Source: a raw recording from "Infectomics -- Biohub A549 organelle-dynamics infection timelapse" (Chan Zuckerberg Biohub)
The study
Live A549 human lung adenocarcinoma cells carrying a fluorescent organelle reporter and an infection sensor are filmed by light-sheet fluorescence and label-free microscopy, with or without virus. For this marker there are six Zika fields (MOI 5, well C2) and six uninfected fields (well C1).

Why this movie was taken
It is one Zika field in a systematic collection on organelle dynamics during infection; it was not chosen for what it shows. Top panel: green, G3BP1 (cytosolic; gathers in stress granules); magenta, mCherry infection sensor. From general knowledge, not the record, such sensors are anchored in the endoplasmic reticulum and move into the nucleus once cut by the viral protease. Bottom panel: label-free phase of the same field, one plane. 66 frames, 30 min apart, 3.5 to 36 h after infection (taking the archive's 'hours post perturbation' as the first frame); 0.186 µm per pixel. Frames 44-45 are empty (black). Fluorescence is a projection that may not span the cells' whole depth, with gamma 0.7 and fixed contrast; the brightest parts can saturate. Bleaching, drift and focus are uncorrected. Fields of one well can overlap.

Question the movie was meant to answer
Do G3BP1 distribution, sensor location and cell shape change over time after Zika virus is added, and if so when and in which cells?

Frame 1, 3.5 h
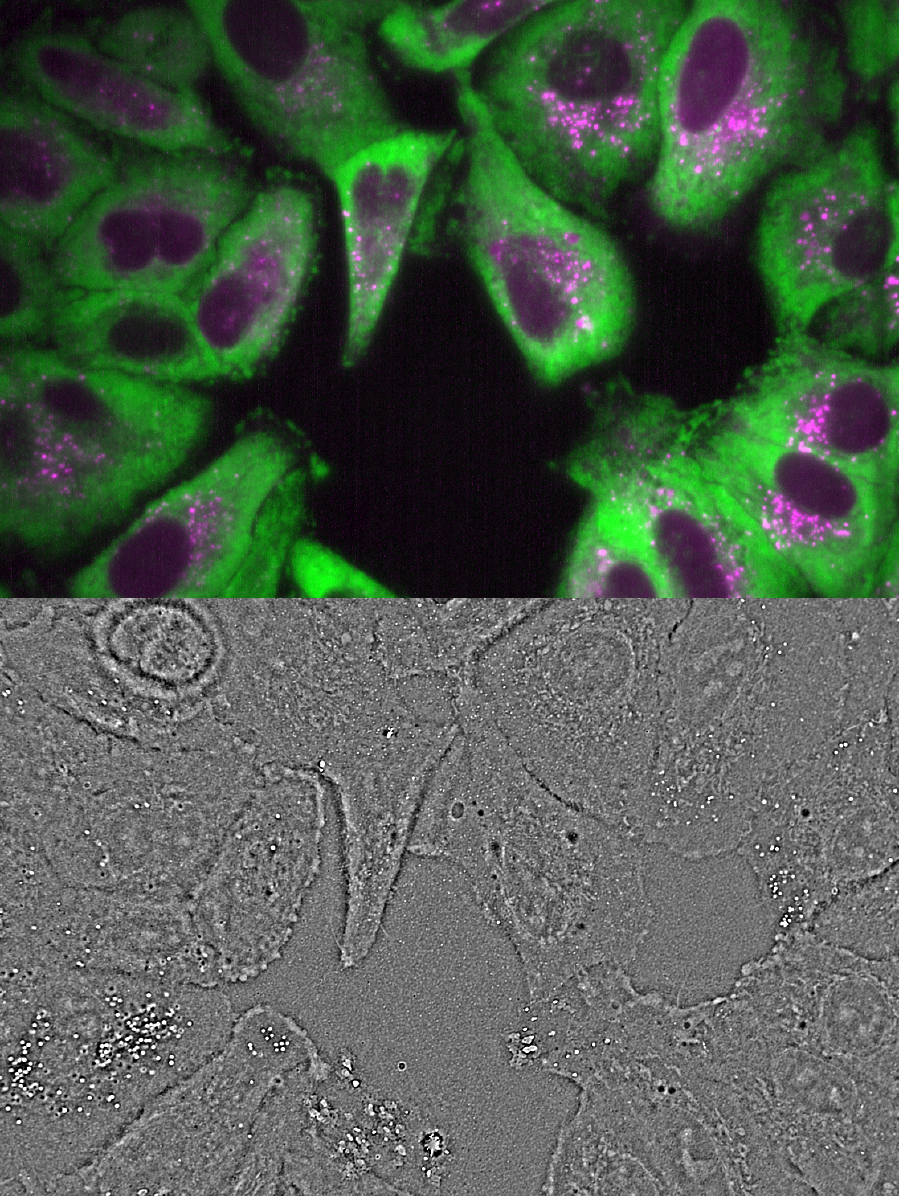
These A549 lung epithelial cells have probably taken up Zika virus but show no clear response yet. Zika typically enters by endocytosis, and its RNA genome is translated at the endoplasmic reticulum (ER) into a polyprotein that the viral NS2B-NS3 protease helps cut. The infection sensor exploits that step: cleavage should free mCherry from the ER to enter the nucleus. G3BP1 is an RNA-binding protein that normally stays dissolved in the cytosol. When stress stalls translation, it condenses with untranslated mRNA into stress granules, a response that Zika is known from other work to dampen. The experiment asks whether and when either reporter relocates, cell by cell.

At 3.5 h, G3BP1 fills the cytoplasm smoothly, is largely excluded from nuclei and forms no obvious granules, so the cells show no sign of a stress-granule response. The sensor lies mostly in puncta beside the nuclei, more numerous in some cells than others. Such spots are probably sensor held in lysosomes or aggregates rather than ER network. Nuclei carry only a faint mCherry signal, a baseline against which later import must be judged. Most cells are spread and attached, bordering a cell-free gap into which they could migrate; one rounded body in phase may be a dividing or loosely attached cell.

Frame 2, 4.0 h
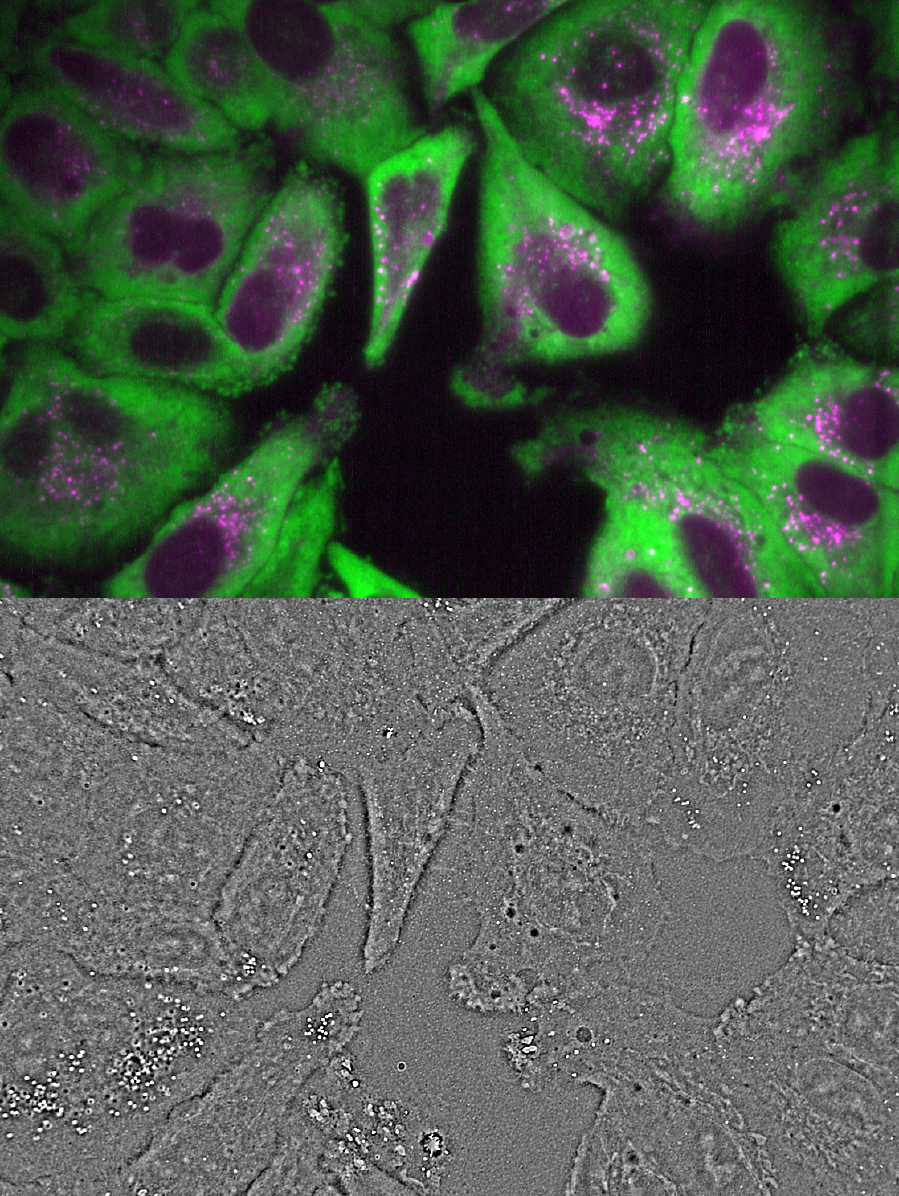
The cells at the edge of the gap are exploring it, while neither reporter indicates an infection response. The teardrop-shaped cell has pushed out a new protrusion within half an hour, with a narrow neck and a fan-shaped tip rimmed by G3BP1-containing cytoplasm. The elongated cell across the gap has also extended a blunt process. Actin polymerization probably drives both, as expected of motile A549 cells with free space, so this is not evidence of a virus effect. In the teardrop cell, the nucleus and sensor puncta have shifted relative to each other, probably as its cytoskeleton reorganizes. Round G3BP1-free holes near the base of its protrusion may be fluid-filled vacuoles.

G3BP1 remains diffuse, and nuclear mCherry has not clearly risen above baseline. The rounded body is gone, and flat cells with nuclei occupy that area; division followed by spreading would fit, but so would a loose cell drifting off.

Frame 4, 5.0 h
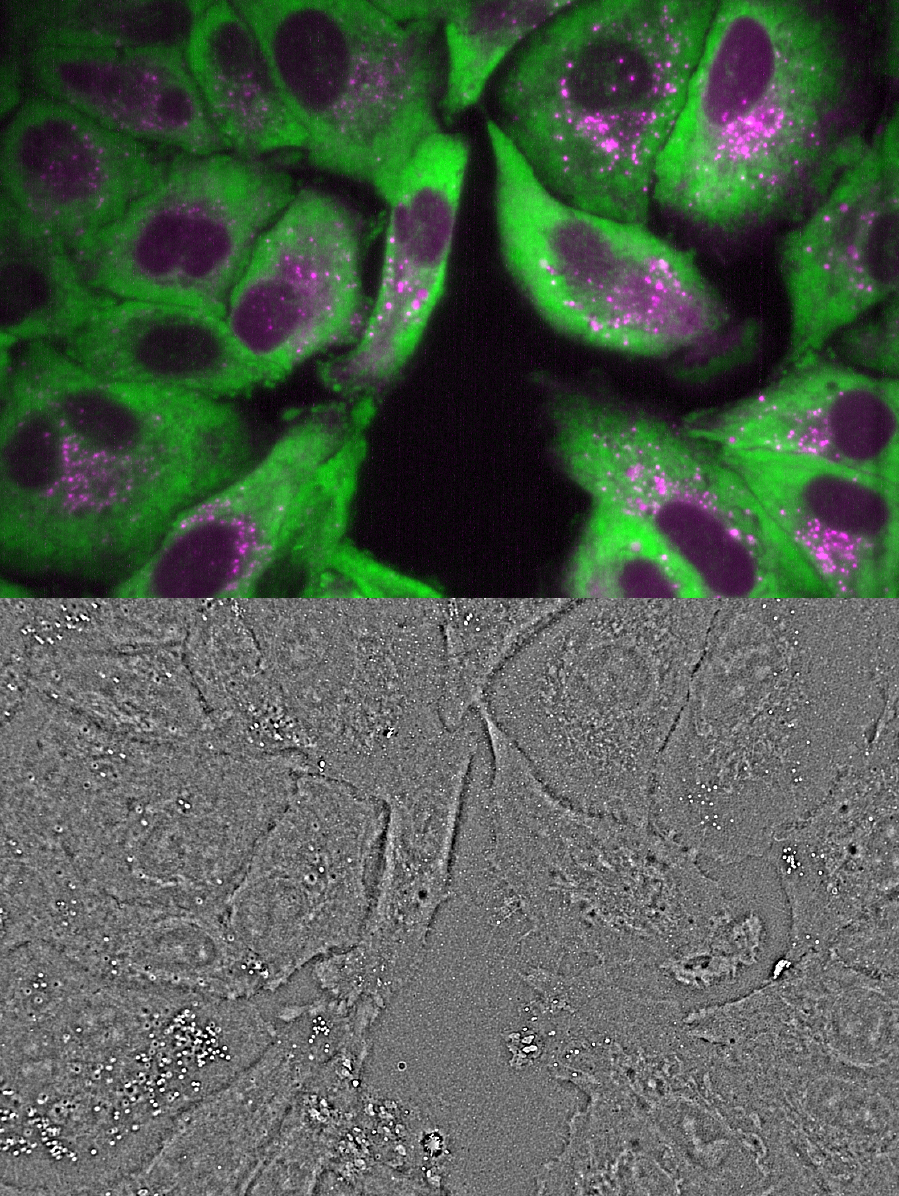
The gap-edge cells are changing direction, while still giving no sign of an infection response. The teardrop cell has given up its earlier protrusion: by 4.5 h it had withdrawn that arm and started a broad, thin lamella on the opposite side, which at 5.0 h ends in a ruffled edge visible in phase. Its sensor puncta passed across the nucleus and now lie between nucleus and new front. Such coordinated repositioning suggests that they are vesicles, probably lysosomes, carried along as microtubules and the centrosome reorient.

The narrow cell beside it made a brief side protrusion at 4.5 h, then lost it and sent its lower end to meet its neighbours, with its nucleus left toward the rear. The cell across the gap has pulled back much of its process. This trial-and-error extension fits ordinary motility without a stable direction.

G3BP1 stays diffuse, and mCherry shows no clear nuclear gain; discrete puncta over one nucleus probably lie above or below it.

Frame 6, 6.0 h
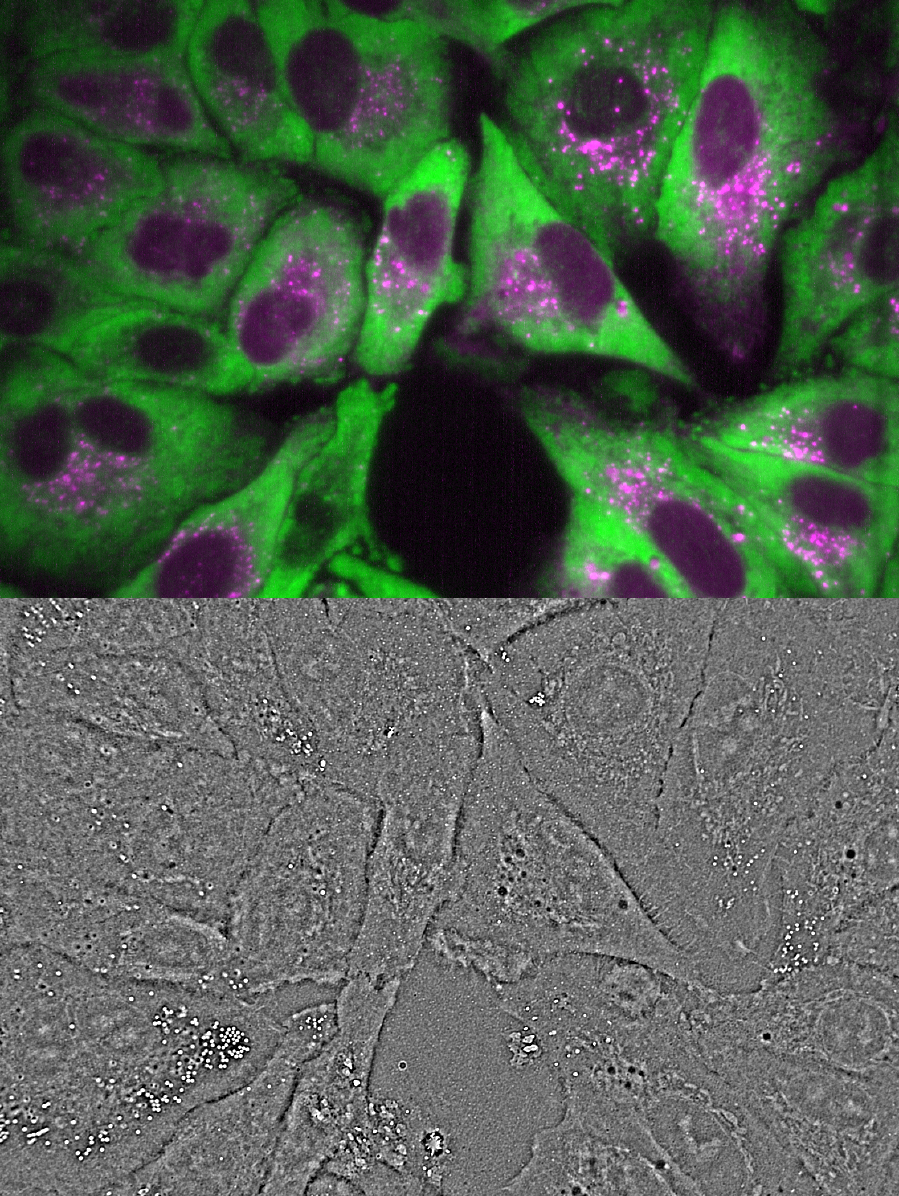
The gap-edge cells are still migrating and are beginning to enclose the free space, with no infection response visible in either reporter. The teardrop cell has re-polarized again. By 5.5 h the side that had been its front reached its neighbours and narrowed toward a point, while a thin lamella appeared on the opposite, gap-facing side. By 6.0 h that lamella ended in a ruffle near the narrow cell, and the cell had become triangular, with comb-like threads, probably retraction fibres, along its far edge. Contact may have stopped the old front (contact inhibition), but the timing alone cannot prove it.

Its sensor puncta again moved between nucleus and new front, strengthening the case for lysosome-like vesicles that follow microtubule and centrosome orientation. The large cell behind it sent a broad protrusion into the space vacated, with puncta spreading into it. Across the gap, a cell's thin lamella appeared at 5.5 h and was withdrawn by 6.0 h.

G3BP1 remains diffuse and nuclear mCherry shows no clear rise.

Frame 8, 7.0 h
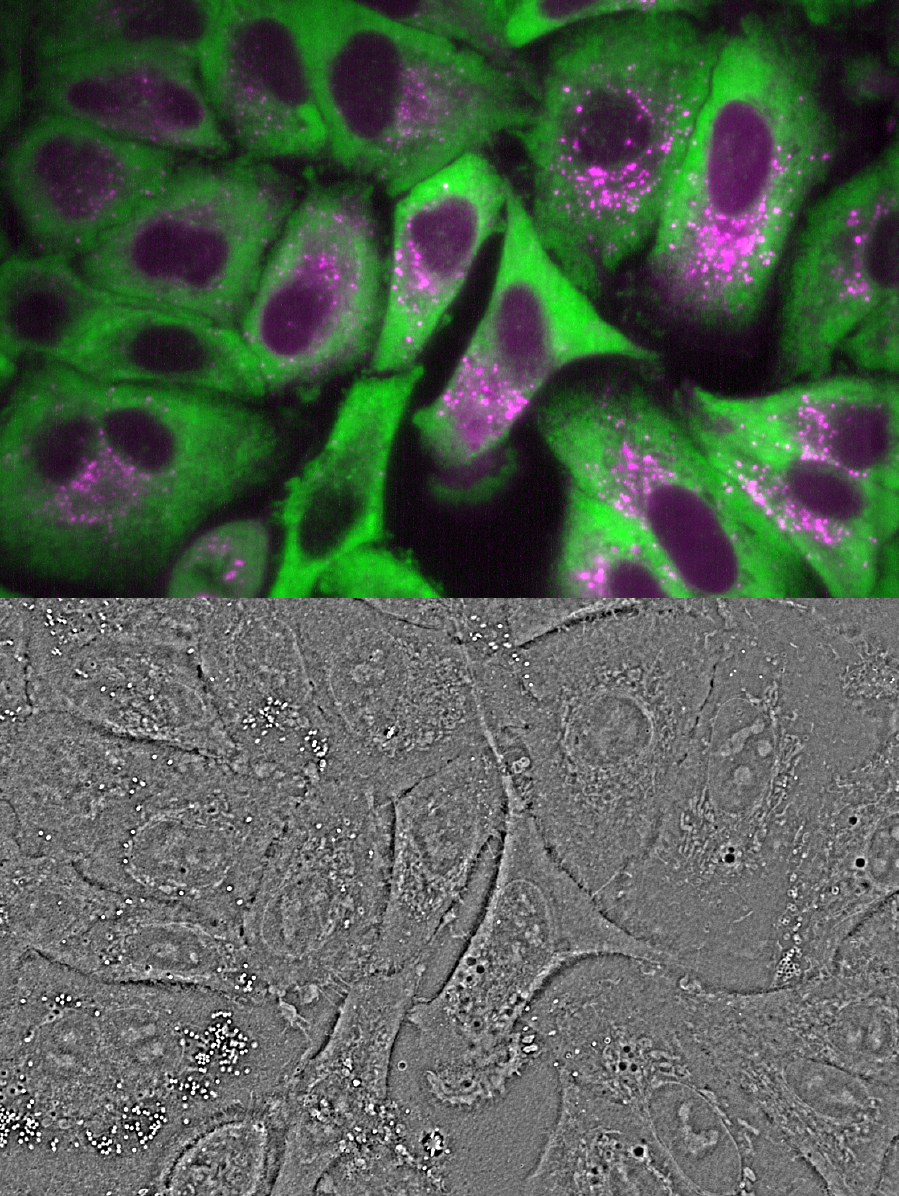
The teardrop cell is now crawling into the gap, holding one front for longer than before. The front that appeared at 5.5 h kept advancing through 6.5 and 7.0 h. The sensor puncta moved forward with it, the nucleus trails, and a slit opened beside the narrow cell as the body slid forward. Its ruffled rim contains G3BP1, probably as cytosol filling thicker ruffles, since no granules are visible there. Whether this direction will last is not yet clear, given how often the cell has turned. The large cell behind drew its cytoplasm back from the space it had entered. Two round G3BP1-free holes near its edge at 6.5 h, no longer evident there at 7.0 h, may have been fluid-filled vacuoles.

Near the lower edge of the field, a cell spread at 6.5 h is compact and sharply rimmed at 7.0 h, with no clear G3BP1-free nucleus. Mitotic rounding with nuclear envelope breakdown would fit, but detachment or injury is possible.

G3BP1 stays diffuse elsewhere, and nuclear mCherry shows no clear rise.

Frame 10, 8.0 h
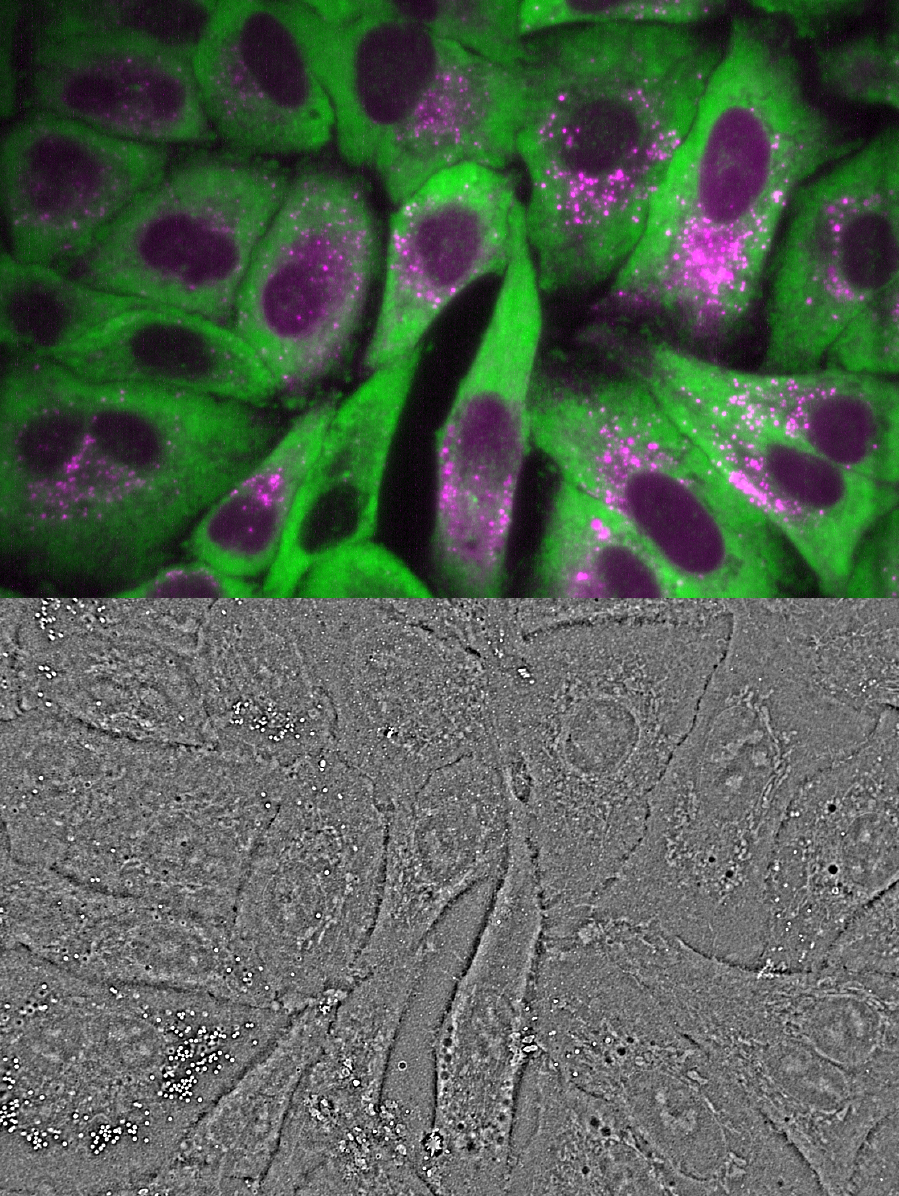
The teardrop cell is still crawling in the direction it chose, now stretched into a long spindle. By 7.5 h it had released its side corner from the neighbouring cells and its nucleus had moved forward. By 8.0 h its front reached the edge of the field, while a tapered tail stayed attached at its starting point. Front traction probably outpaces rear adhesion release. Its sensor puncta remain ahead of and beside the nucleus, consistent with vesicles carried along with the moving cell.

The compact cell near the lower edge now looks like it was in mitosis, not injured. At 7.5 h two small adjacent cells occupied its place, and by 8.0 h one had spread into a spindle with a clear G3BP1-free nucleus, as expected of a daughter re-entering interphase. The other lies partly out of view. This suggests that at least this cell could still divide in the infected well.

G3BP1 stays diffuse and nuclear mCherry shows no clear rise, so there is still no infection response.

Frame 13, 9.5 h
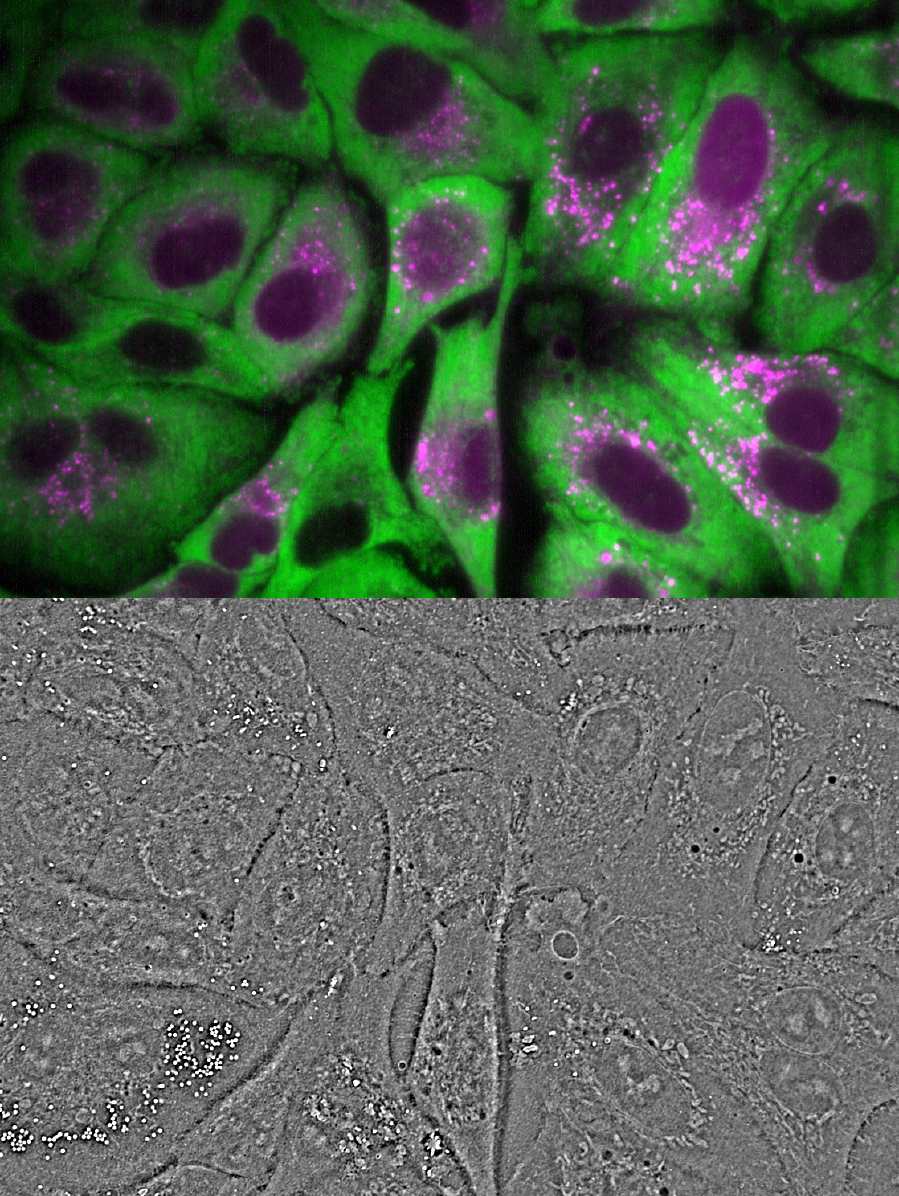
The teardrop cell has turned again, so even its longest run did not fix its direction. By 8.5 h it sent a small process sideways into the gap. By 9.0 h a thin lamella curled up from that flank, and by 9.5 h it had become a broad, G3BP1-filled front nearly spanning the gap toward the upper neighbour. The old tail thinned to a thread along the opposite edge. The puncta shifted beside the nucleus on the new-front side, again consistent with vesicle repositioning during repolarization.

Nuclear mCherry now looks brighter in one cell, the puncta-rich cell up and across the gap, whose nucleus was already among the brightest at 8.0 h. It has gained roughly 30% since then, even though the field's background level drops at 9.5 h, and other nuclei show no matching rise. This could be the first sensor cleavage, but the gain is small and needs to persist.

The large neighbour's thin margin shows lobes and a round G3BP1-poor vacuole at 9.5 h, perhaps a macropinosome. G3BP1 forms no clear granules.

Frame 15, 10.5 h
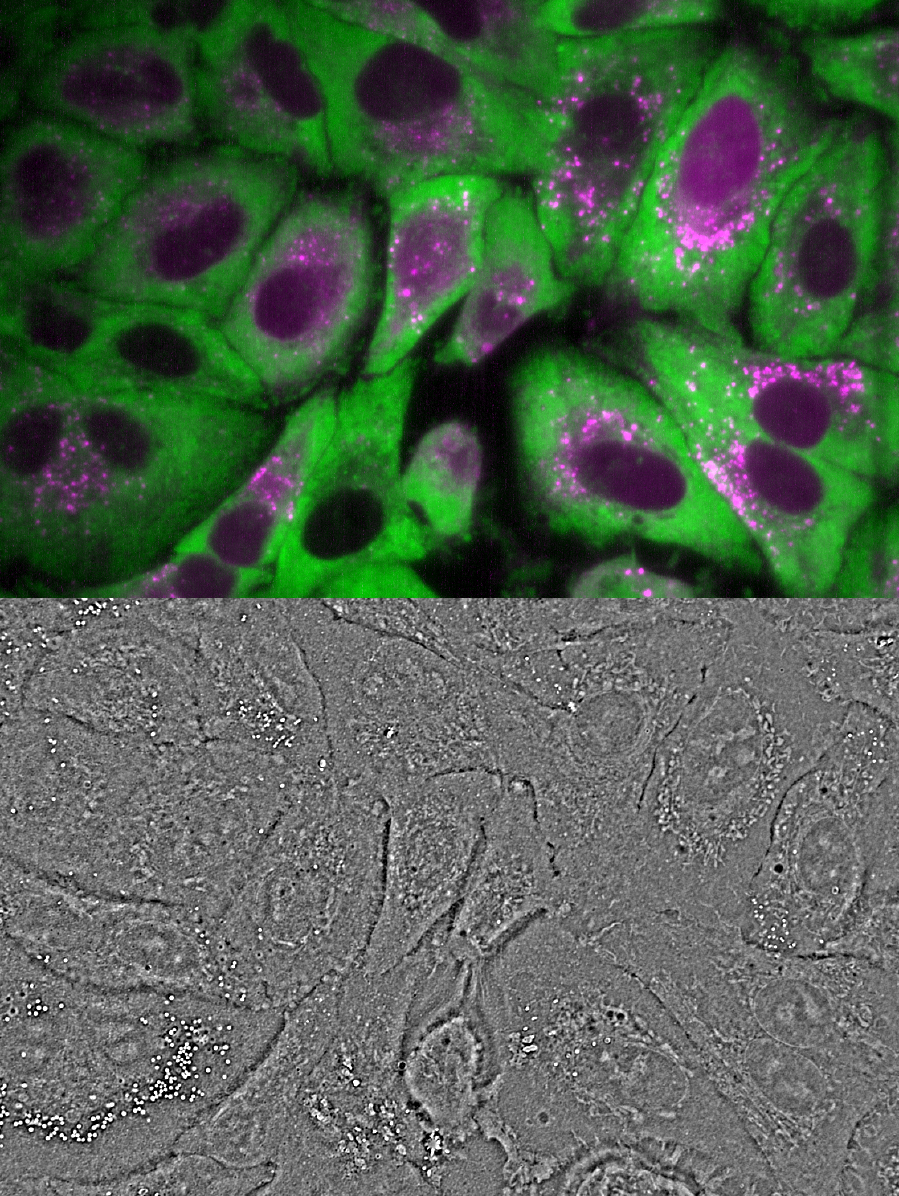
The teardrop cell has divided, so its turn at 9.5 h was followed by mitosis rather than further crawling. At 10.0 h it had rounded up, and G3BP1 filled it except for an irregular central patch, as expected if the nuclear envelope had broken down around condensed chromosomes. By 10.5 h two smaller cells lay at opposite ends of the gap, each with a nucleus and joined by thin strands in phase, probably an intercellular bridge or retraction fibres. The upper one had spread against its neighbours, perhaps guided by adhesions left by the mother. Both carry mCherry signal, with clear puncta in the upper one.

Another cell at the lower edge has rounded at 10.5 h and may also be entering mitosis. The large neighbour has withdrawn its lobed, vacuolated margin.

Nuclear mCherry in the puncta-rich cell across the gap has persisted and risen by about another fifth since 9.5 h, while other nuclei stay low. That favours early sensor cleavage in this cell, though the gain is still modest. G3BP1 forms no clear granules.

